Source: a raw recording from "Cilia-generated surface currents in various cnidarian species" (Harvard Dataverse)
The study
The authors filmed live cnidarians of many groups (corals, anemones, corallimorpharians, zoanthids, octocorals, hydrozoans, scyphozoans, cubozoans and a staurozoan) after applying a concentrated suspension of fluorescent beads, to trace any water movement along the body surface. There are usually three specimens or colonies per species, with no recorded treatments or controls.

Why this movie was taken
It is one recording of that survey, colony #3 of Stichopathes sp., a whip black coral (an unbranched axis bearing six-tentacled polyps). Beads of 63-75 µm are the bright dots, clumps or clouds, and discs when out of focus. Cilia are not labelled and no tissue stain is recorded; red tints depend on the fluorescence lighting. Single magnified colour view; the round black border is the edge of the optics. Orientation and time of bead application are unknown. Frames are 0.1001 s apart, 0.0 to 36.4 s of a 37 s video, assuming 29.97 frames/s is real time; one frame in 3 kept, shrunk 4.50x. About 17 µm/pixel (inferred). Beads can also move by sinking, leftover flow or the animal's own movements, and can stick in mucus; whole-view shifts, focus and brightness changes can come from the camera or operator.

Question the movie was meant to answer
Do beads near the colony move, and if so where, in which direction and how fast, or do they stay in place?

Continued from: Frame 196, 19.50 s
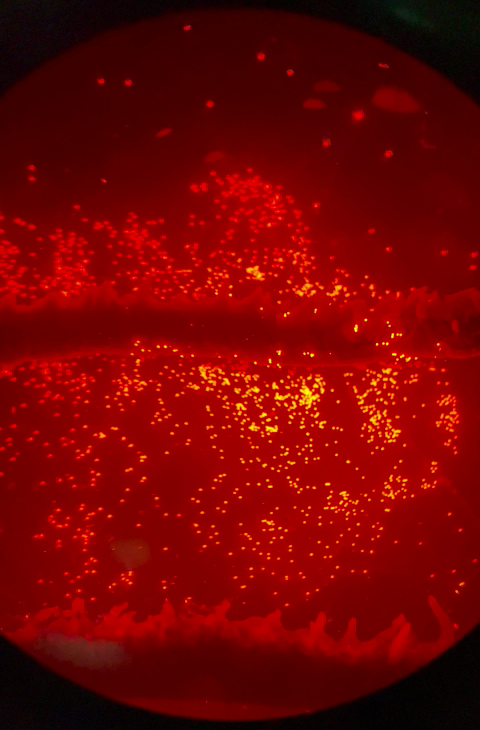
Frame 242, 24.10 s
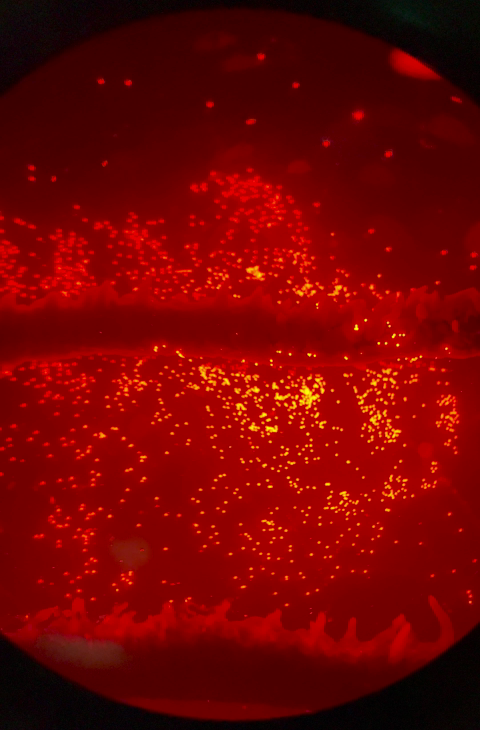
Beads reaching the upper tissue change course, as if handed from the water to the surface. A sharp bead that had drifted obliquely over the fringe now runs along the body instead and curves back toward the tentacle bases, 0.6 mm in 4.6 s (0.14 mm/s). Others over the body slide 0.5-0.8 mm forward toward the smooth margin, and those already there run 0.5-0.6 mm along it (0.11-0.13 mm/s, slightly slower). Turning at the surface, and in different directions at different places, fits ciliary transport better than drag from one passing current.

The water above still shears in layers. A large blurred aggregate moves toward the upper stretch and backward along it at about 0.6 mm/s, crossing settled beads without shifting them, then fades; another enters behind it. Sharper lone beads instead go forward and toward the whip, about 2 mm at 0.4-0.45 mm/s. Two neighbouring blurred discs part, widening their gap from about 0.4 to 1.1 mm as one continues backward and the other turns nearly straight toward the whip, probably at different depths. The arc, clump and tentacle postures are unchanged.

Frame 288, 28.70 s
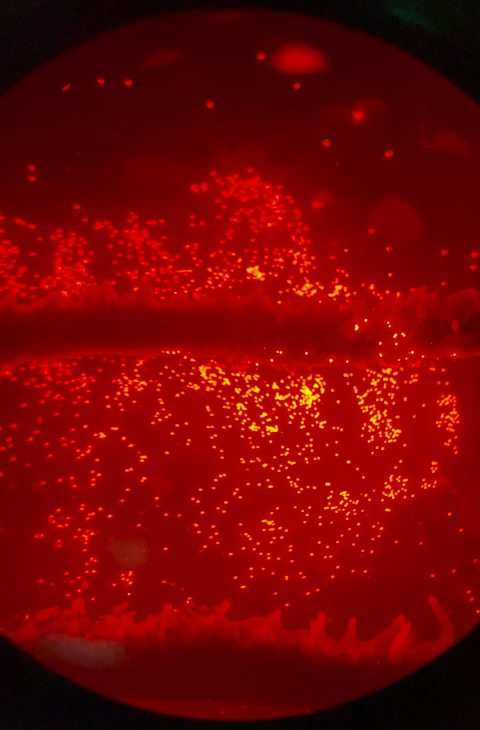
The surface stream keeps its direction while the distant water changes course. Along the smooth margin, beads run 0.55-0.8 mm forward in 4.6 s (0.12-0.18 mm/s), and a bead still over the body slides 0.55 mm to join them; few are left on the body behind them. Far out, the aggregate that entered last follows neither the path nor the pace of its predecessors: it runs almost parallel to the whip, backward, about 1.9 mm (0.4 mm/s), without approaching. A large, strongly defocused disc nearer the upper tentacles also slides backward at 0.35 mm/s and slightly away from the whip. These paths probably reflect slow recirculation in the vessel.

Beads at the margin therefore travel opposite to that distant water, and their pace has hardly changed since the start, so the stream does not depend on it. Sharper loose beads do still drift forward and toward the whip at about 0.4 mm/s, so an overlying contribution cannot be excluded. They cross the resting patch without shifting it. The arc, clump and tentacles are unchanged.

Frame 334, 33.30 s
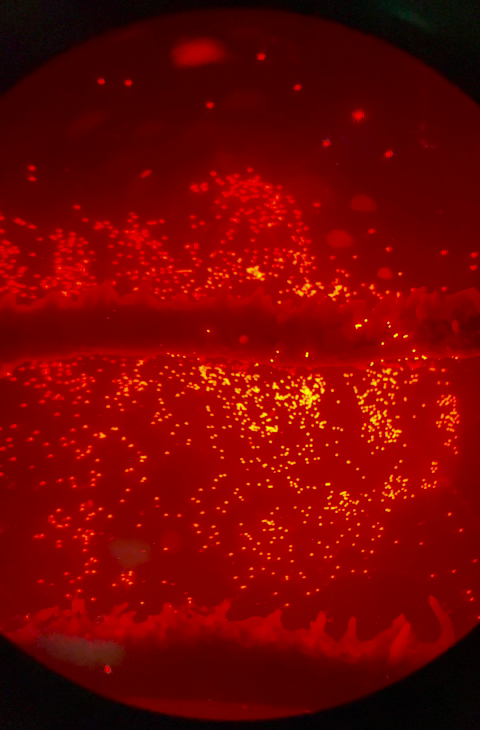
The margin stream continues, now with few beads left to show it. Four beads along the smooth margin run 0.45-0.7 mm forward in 4.6 s (0.1-0.15 mm/s), and two near the upper tentacle tips edge about 0.15 mm outward, while most remaining beads on the body are held in place. The decline is in bead numbers, not in the speed of those still moving, so the surface has been cleared more than stilled.

A sharp bead crosses the upper tentacle fringe and body at 0.2 mm/s without sticking, while two blurred discs cross the same body in nearly the same direction at 0.4 mm/s. The sharp bead is probably deeper, closer to the epidermis, where friction slows a passing current; toward the end of the interval its path starts to flatten along the whip.

The layers still oppose each other. The distant aggregate continues backward at just under 0.4 mm/s, a lone bead goes forward and toward the whip at 0.4 mm/s, and another crosses the lower body almost straight at about 0.3 mm/s. The arc, clump and tentacle postures are unchanged.

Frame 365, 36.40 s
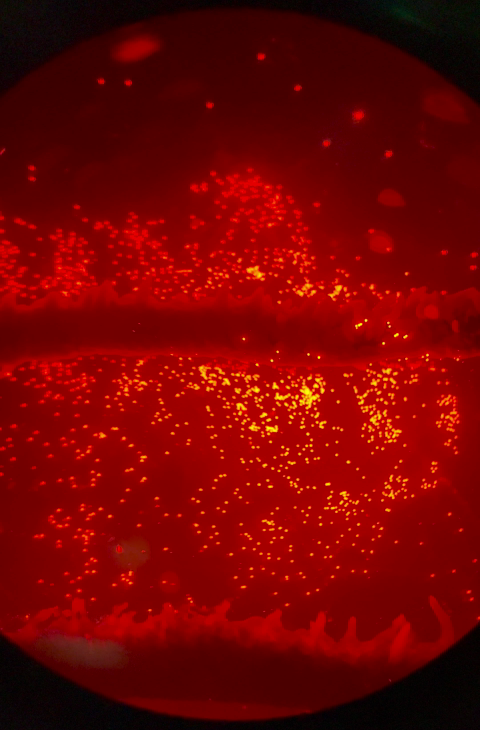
A late arrival shows the surface stream still running as the recording ends. The sharp bead that slid obliquely over the upper fringe turns and runs along the whip, 0.6 mm in 3.1 s (0.2 mm/s), slanting gently toward the smooth margin as earlier beads did there. Its speed does not drop at the turn, whereas blurred discs cross the same body straight at about 0.35 mm/s. A change of direction without a change in the water above suggests it has entered flow made at the tissue, probably by cilia. Three beads at the smooth margin also move 0.2-0.3 mm forward; most others there are held.

A blurred disc passes over the upper tentacle fringe onto the body by about 1.1 mm, and no tentacle bends or holds it. Beyond the fringe, two discs drift forward at about 0.2 mm/s while the distant aggregate goes backward at 0.3 mm/s, so opposing currents persist. The arc and clump stay still. The polyps end as they began, extended and without visible capture, but their surface has not been idle.

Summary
This whip black coral held its six-tentacled polyps extended for 36 s, with no visible bending, contraction or capture. Three movements overlapped. First, the delivered bead patch fanned outward over the gap between the two stretches and came to rest by about 4-5 s, as the suspension spread and settled. Second, loose beads kept drifting at other depths, mostly at 0.2-0.45 mm/s and up to about 0.9 mm/s, in opposing directions; they crossed the fringes in straight lines, probably above the polyps.

Third, beads on the upper stretch moved along the tissue itself. Some slid forward and toward the smooth margin, then ran along it; others climbed the polyps toward the tentacles. The moving ones kept a steady pace, typically 0.1 and up to about 0.2 mm/s, long after the floor beads stopped. The body gradually cleared, from nearly 120 beads at 0 s to about 70 at 8.5 s, 47 at 15.8 s and 24 at 36.4 s, while the settled patch beside it stayed.

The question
Largely answered for where, which way and how fast. Beads on the floor and beside the upper tentacles stayed in place after the first seconds. Beads over the upper body moved forward along the whip almost without exception, mostly ending at or along the smooth margin, and a smaller group moved toward the tentacles at 0.1 mm/s or less.

The cause is probably ciliary. Successive beads repeated the same bends, beads moved toward the tentacles against the loose beads passing over them, and their speed did not decay. In another recording of this survey (colony 1), beads along the smooth margin also travelled along the whip against the drift of suspended beads. Other work found beating cilia on Stichopathes, near-surface flow averaging 0.34 mm/s, ciliary flow spreading from mouth to tentacles, and strong flow toward the tip on the polyp-free side (PMC13319206). Sliding off a curved surface, mucus and overlying water may contribute; without bead heights or a cilia-arrested control, cilia are favoured, not proven.

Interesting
1. The body sheds beads while its surroundings keep them. The loss is certain, and the steady stream along the tentacle-free margin looks like a cleaning route away from the mouths. Compare living and cilia-inhibited whips in still water, with side views to measure bead height; the stream should stop with the cilia.

2. Beads part in two directions on the same polyps. From about 5 s, and most clearly at 10-24 s, some climb toward the tentacles while others head for the smooth margin. The divergence is measured; that it separates feeding from cleaning is a guess. Close-up filming of mouths with food-sized and inert particles would test it.

3. A few beads stay near tentacle bases at one end of the upper stretch. From 15.8 to 36.4 s three barely moved and others shifted only 0.1-0.2 mm. Mucus, early capture or slack water could hold them. Gentle rinsing and mucus staining would distinguish these.

4. Tentacles do not visibly respond to beads overlapping their tips (7.5-10.6 s). The beads may pass above them, or inert plastic may lack feeding cues. Touch tentacles with plain and food-coated beads while filming from the side.

